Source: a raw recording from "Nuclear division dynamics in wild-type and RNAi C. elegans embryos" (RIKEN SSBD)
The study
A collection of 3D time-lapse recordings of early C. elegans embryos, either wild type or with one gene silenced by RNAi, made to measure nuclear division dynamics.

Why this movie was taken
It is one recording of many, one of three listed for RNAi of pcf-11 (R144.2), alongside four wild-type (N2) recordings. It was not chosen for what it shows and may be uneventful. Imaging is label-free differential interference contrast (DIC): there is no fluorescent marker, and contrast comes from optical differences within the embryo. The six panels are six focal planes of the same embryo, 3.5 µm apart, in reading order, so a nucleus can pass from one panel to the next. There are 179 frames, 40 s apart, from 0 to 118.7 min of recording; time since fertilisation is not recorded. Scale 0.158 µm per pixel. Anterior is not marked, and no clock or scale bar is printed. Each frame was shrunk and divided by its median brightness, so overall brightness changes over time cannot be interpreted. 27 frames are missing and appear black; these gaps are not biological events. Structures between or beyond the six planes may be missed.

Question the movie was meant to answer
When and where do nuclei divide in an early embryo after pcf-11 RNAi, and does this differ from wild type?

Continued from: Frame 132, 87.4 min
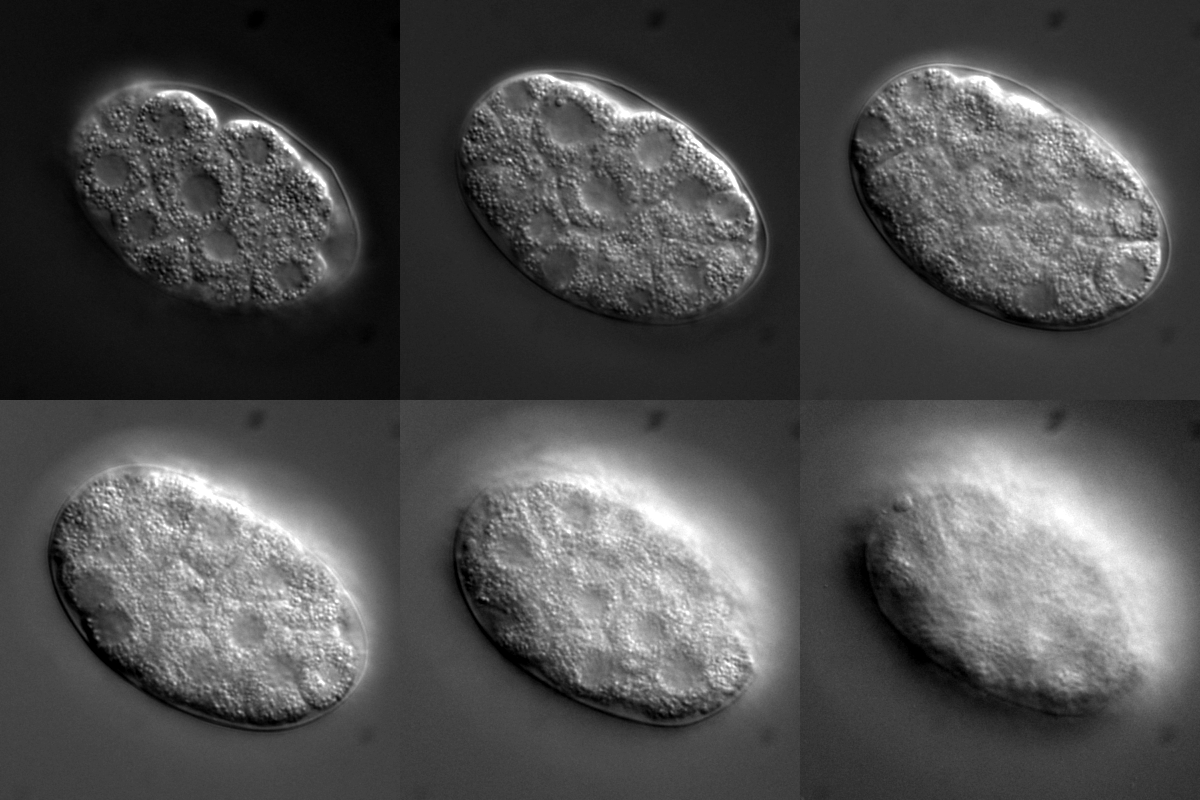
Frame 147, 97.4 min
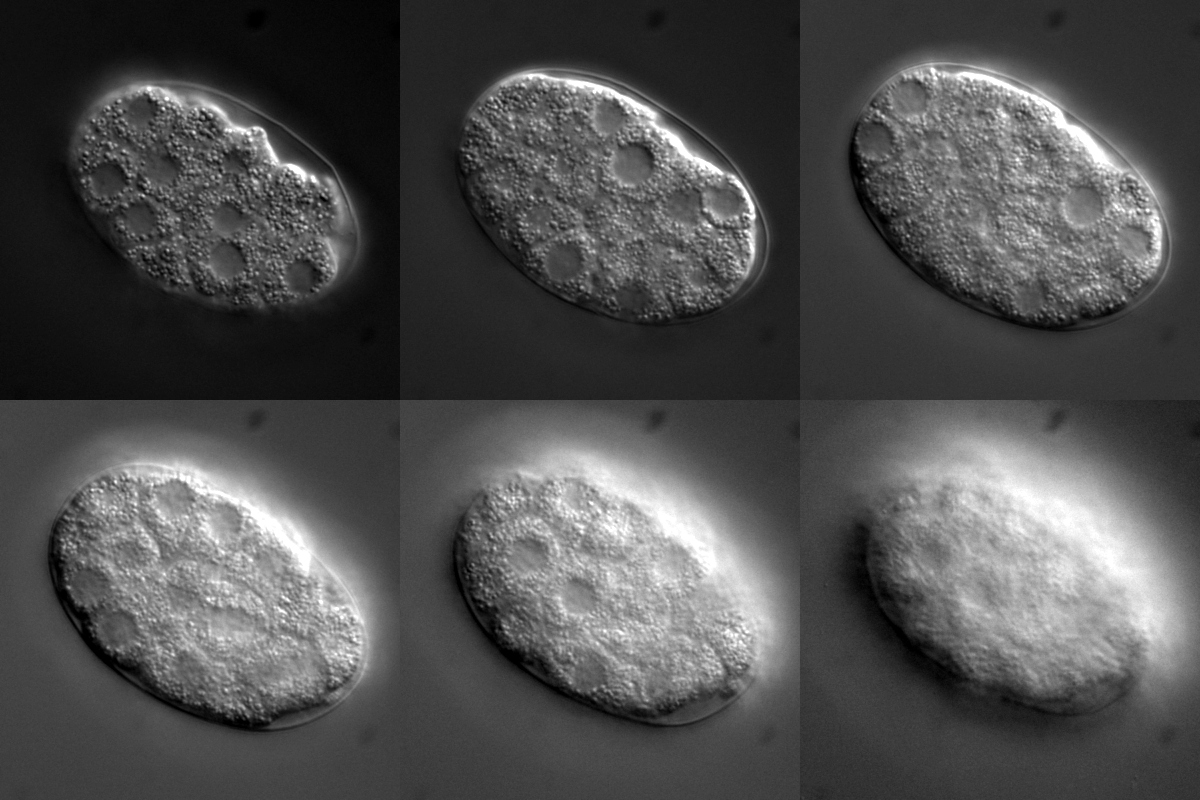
The two MS daughters have divided while Ea stays in interphase, so the wild-type-like E-cycle delay now shows directly. Both MS nuclei fade by 89.4 min, probably as their envelopes break down. By 92.0 min a deep cleft lies farther forward, parting a rounded lobe from the flank cell and probably marking its furrow; smaller discs then appear around both cells by 96.0–97.4 min.

Ea keeps a large, sharp nucleus about 28 min after E cleaved, whereas the MS daughters waited only some 20 min. In wild type this delay depends on embryonic endoderm transcription, so pcf-11 RNAi has not abolished that output here, although knockdown strength is unknown.

Ea's nucleus also shifts inward and its bulging surface flattens, then becomes concave by 97.4 min. A large nucleus beside it, probably Ep's, sinks about one plane. Gastrulation may be starting through apical actomyosin contraction, but neither cell is visibly covered. Many AB nuclei remain crisp, while elongated granule-poor zones in the fourth plane suggest other cells, possibly C's daughters, entering mitosis.

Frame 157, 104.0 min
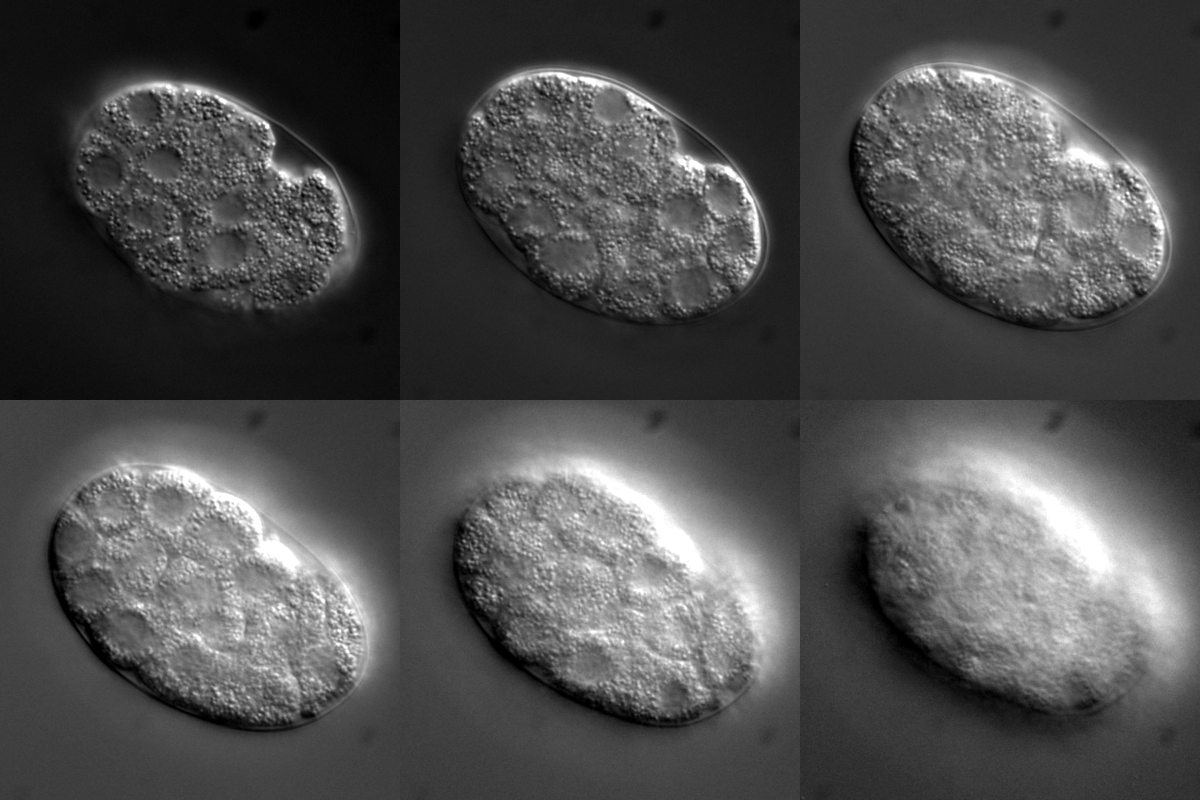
The embryo is probably starting gastrulation at the E cells, but Ea seems to enter mitosis first. A shallow dent on the flank sharpens from about 102 min, and by 104.0 min a deep notch overlies Ep, between an anterior bulge and the small posterior cells. Ep's intact nucleus argues against a cleavage furrow. In wild type, apical actomyosin contraction draws Ea and Ep inward while MS- and P4-lineage neighbours close over them; myosin is not visible here and complete covering is unproven.

Ea's large nucleus stays smooth to 102.0 min, is paler and elongated at 102.7 min and is gone by 104.0 min. No equally clear disc appears above or below, so envelope breakdown is likelier than sinking. This is about 34 min after E cleaved, early against a wild-type cycle of 42 ± 2 min (PMC4152275), though still far longer than the MS daughters' wait. pcf-11 RNAi may have weakened Ea's delay. The anterior bulge could partly be Ea rounding.

Clefts and rounded cells appear at the posterior dorsal side by 98.7 min, and discs are present there later, fitting division of C's daughters. Several presumed AB nuclei persist, larger or uneven, perhaps in late interphase.

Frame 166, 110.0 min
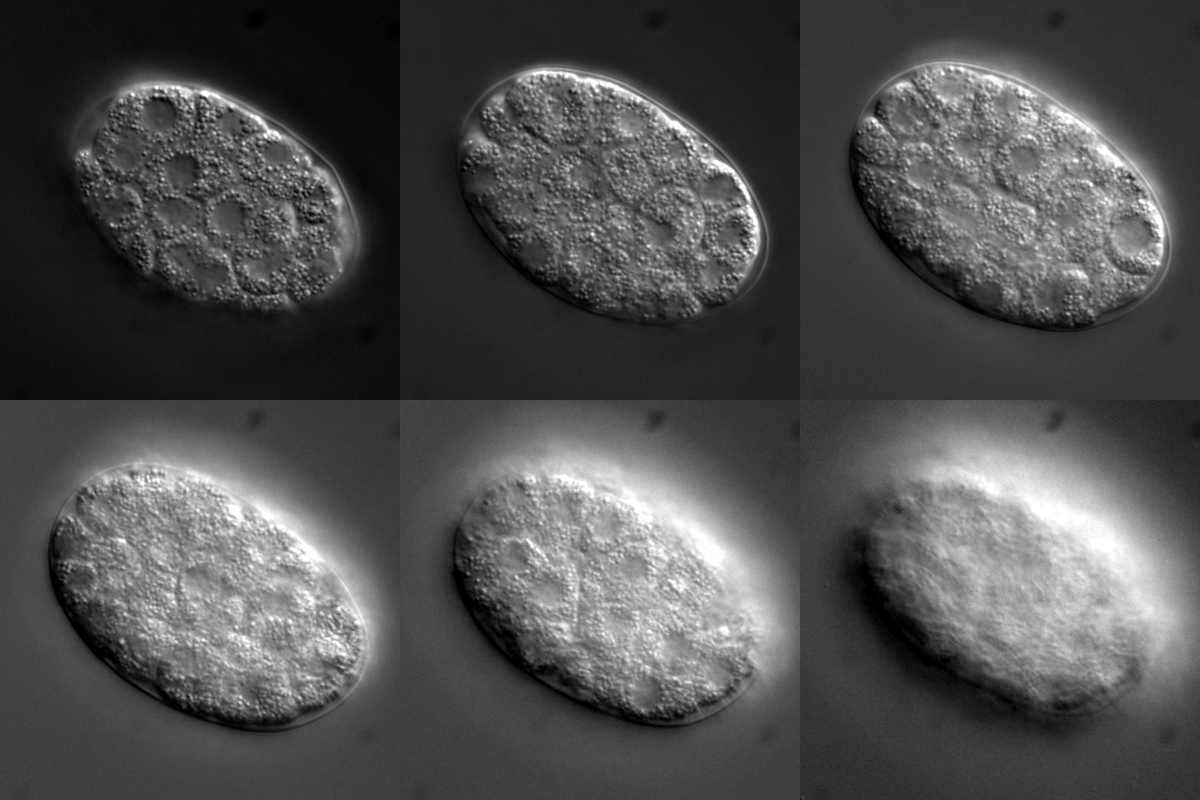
The embryo is closing the flank notch over the presumed Ep, and Ep then probably enters mitosis. The gap narrows at 105.4 min as its lips draw together, is shallow by 106.7 min, and by 110.0 min gives way to an almost smooth surface. Ep's nucleus stays large and crisp to 108.7 min and shifts about 3 µm inward, while neighbouring granular cytoplasm fills the space outside it. Neighbours spreading over Ep thus help close it, as in wild type, where contractions of the E-cell surface are coupled to advancing neighbours (PMC3583717); six planes cannot prove complete covering.

By 110.0 min Ep's nucleus is blurred inside a rounded outline, so mitotic rounding is likelier than a shift in depth. This is about 40 min after E cleaved, near the wild-type length. A new smooth disc, absent at 105.4 min, sharpens by 108.7 min one plane below Ea's former place. It is probably a re-formed Ea daughter, so Ea seems to have led Ep by several minutes.

The AB cohort has probably divided too: its large nuclei fade by 106.7 min, and smaller, rounded cells with distinct discs appear by 110.0 min, some 27 min after the previous round. The cycle thus keeps lengthening under pcf-11 RNAi. A posterior germline-side nucleus, D or P4, persists.

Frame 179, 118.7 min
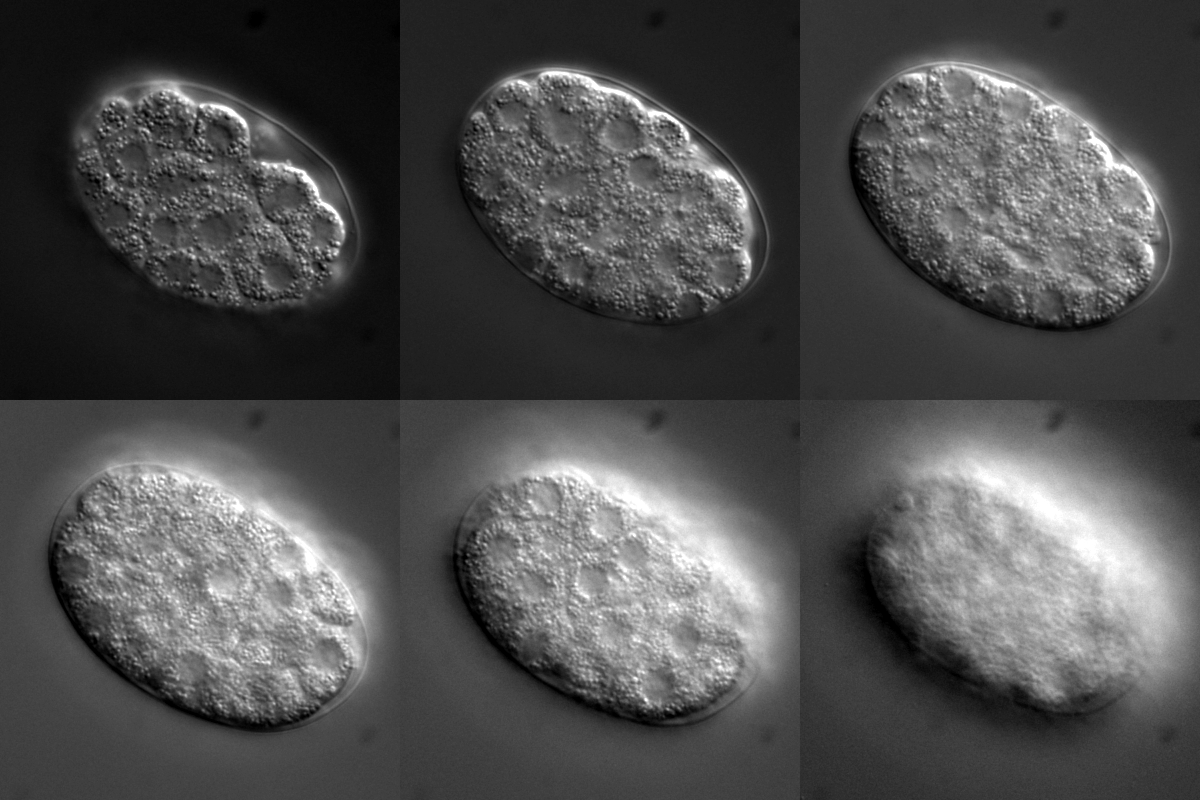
The embryo is reshaping its surface while many cells sit in interphase after the last AB round. Distinct nuclei now lie at several depths, including a cluster in the fifth plane that stays clear from 112.7 min, confirming that nuclei have re-formed after the AB cohort's division.

One flank, nearly smooth at 110.0 min, draws back from the shell by 112.7 min. By 116.0–118.7 min a deep cleft separates anterior from posterior cells in the shallowest plane, and the exposed cells round outward. Intact nuclei beside the cleft argue against a cytokinetic furrow. Apical contraction in renewed gastrulation movements is likelier, though loosened adhesion or rolling could contribute, so the earlier closure was not the end of remodelling.

Ep's large disc is gone from the middle planes by 111–112 min, so Ep has probably divided; its daughters cannot be traced securely. The posterior germline-side nucleus blurs at 112.7 min, and bulging cells with nuclei occupy that end later. This could be D dividing, or movement in depth.

pcf-11 RNAi has not stopped proliferation by the recording's end; subtler delays need comparison with the wild-type recordings.

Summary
The early *C. elegans* embryo divides on a lineage-specific timetable, with dynein and microtubules positioning nuclei while cortical actomyosin shapes and cleaves cells. The zygote relaxed a pseudocleavage furrow (0–2.7 min), its pronuclei met posteriorly by 4.7 min and moved to mid-cell by 7.3 min, and it cleaved unequally by about 12 min. AB divided at 27–28 min and P1 about 3 min later. ABa and ABp divided together at 44–48 min, followed by EMS (48–49) and P2 (about 52).

AB-lineage rounds followed at about 59–64, 77–83 and 107–110 min. MS and E divided at 67–72 min, then probably C and P3 by about 79 min. The MS daughters lost their nuclei at 88–89 min and furrowed at about 92. Ea probably entered mitosis at 103–104 min and Ep at 109–111. A notch over presumed Ep deepened by 104 min and was covered by 110 min, probably the start of gastrulation. Another cleft opened by 116–119 min among interphase cells.

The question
The movie answers this partly. It times divisions well to eight cells (frames at 12.0, 27.3, 31.3, 44.0–52.7 min), then mostly by cohort (61.4–66.7, 79.4–87.4, 110.0 min). First mitosis lay at mid-cell along the long axis; P1 cleaved behind AB and P2 at the posterior end; ABa and ABp separated nuclei largely in depth. Order, asymmetry and lengthening AB cycles resemble wild type. In one N2 recording E cleaved about 52 min after the zygote, against 58 min here, a slight slowing that temperature alone could cause. No block was seen. Ea's short cycle is the main possible difference. Late identities, black gaps, limited depth, untraced Ea and Ep daughters, and unknown temperature and knockdown strength limit later timing.

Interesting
1. Ea's nucleus broke down about 34 min after E cleaved and Ep's about 40 min, both well after the MS daughters' 20 min wait. In the N2 recording both presumed E-daughter nuclei lasted at least 42 min, and published wild-type cycles are 42 ± 2 min, shortened to 32 min without wee-1.1 (PMC4152275). The E delay thus survives, but Ea's may be weakened by poorer embryonic transcription. Confidence is moderate for the timing and low for the cause, from one embryo. Time Ea and Ep in the replicates, and measure PCF-11, *wee-1.1* and *end-1* expression.

2. The pseudocleavage furrow at 0 min was so deep that the lobes looked separate in deeper planes, yet it opened within minutes. The narrowest neck in the second and third planes was about 0.6–0.7 of the smaller lobe's width in all three pcf-11 embryos and 0.70–0.77 in two N2 embryos. Cortical contractility may be slightly raised, or this may be normal variation. The difference is small and some recordings may start after the peak. Test with more embryos and labelled myosin.

3. ABp bulged after 36 min and its nucleus moved about 2.3 µm inward within 80 s and stayed there, while EMS's nucleus moved about 2.5 µm outward by 41 min. Microtubule centring, new P2 contact or changing cortical tension may be responsible; rolling is possible. The movement is clear; its cause is a guess. Track centrosomes and membranes in 3D, with and without P2 contact.

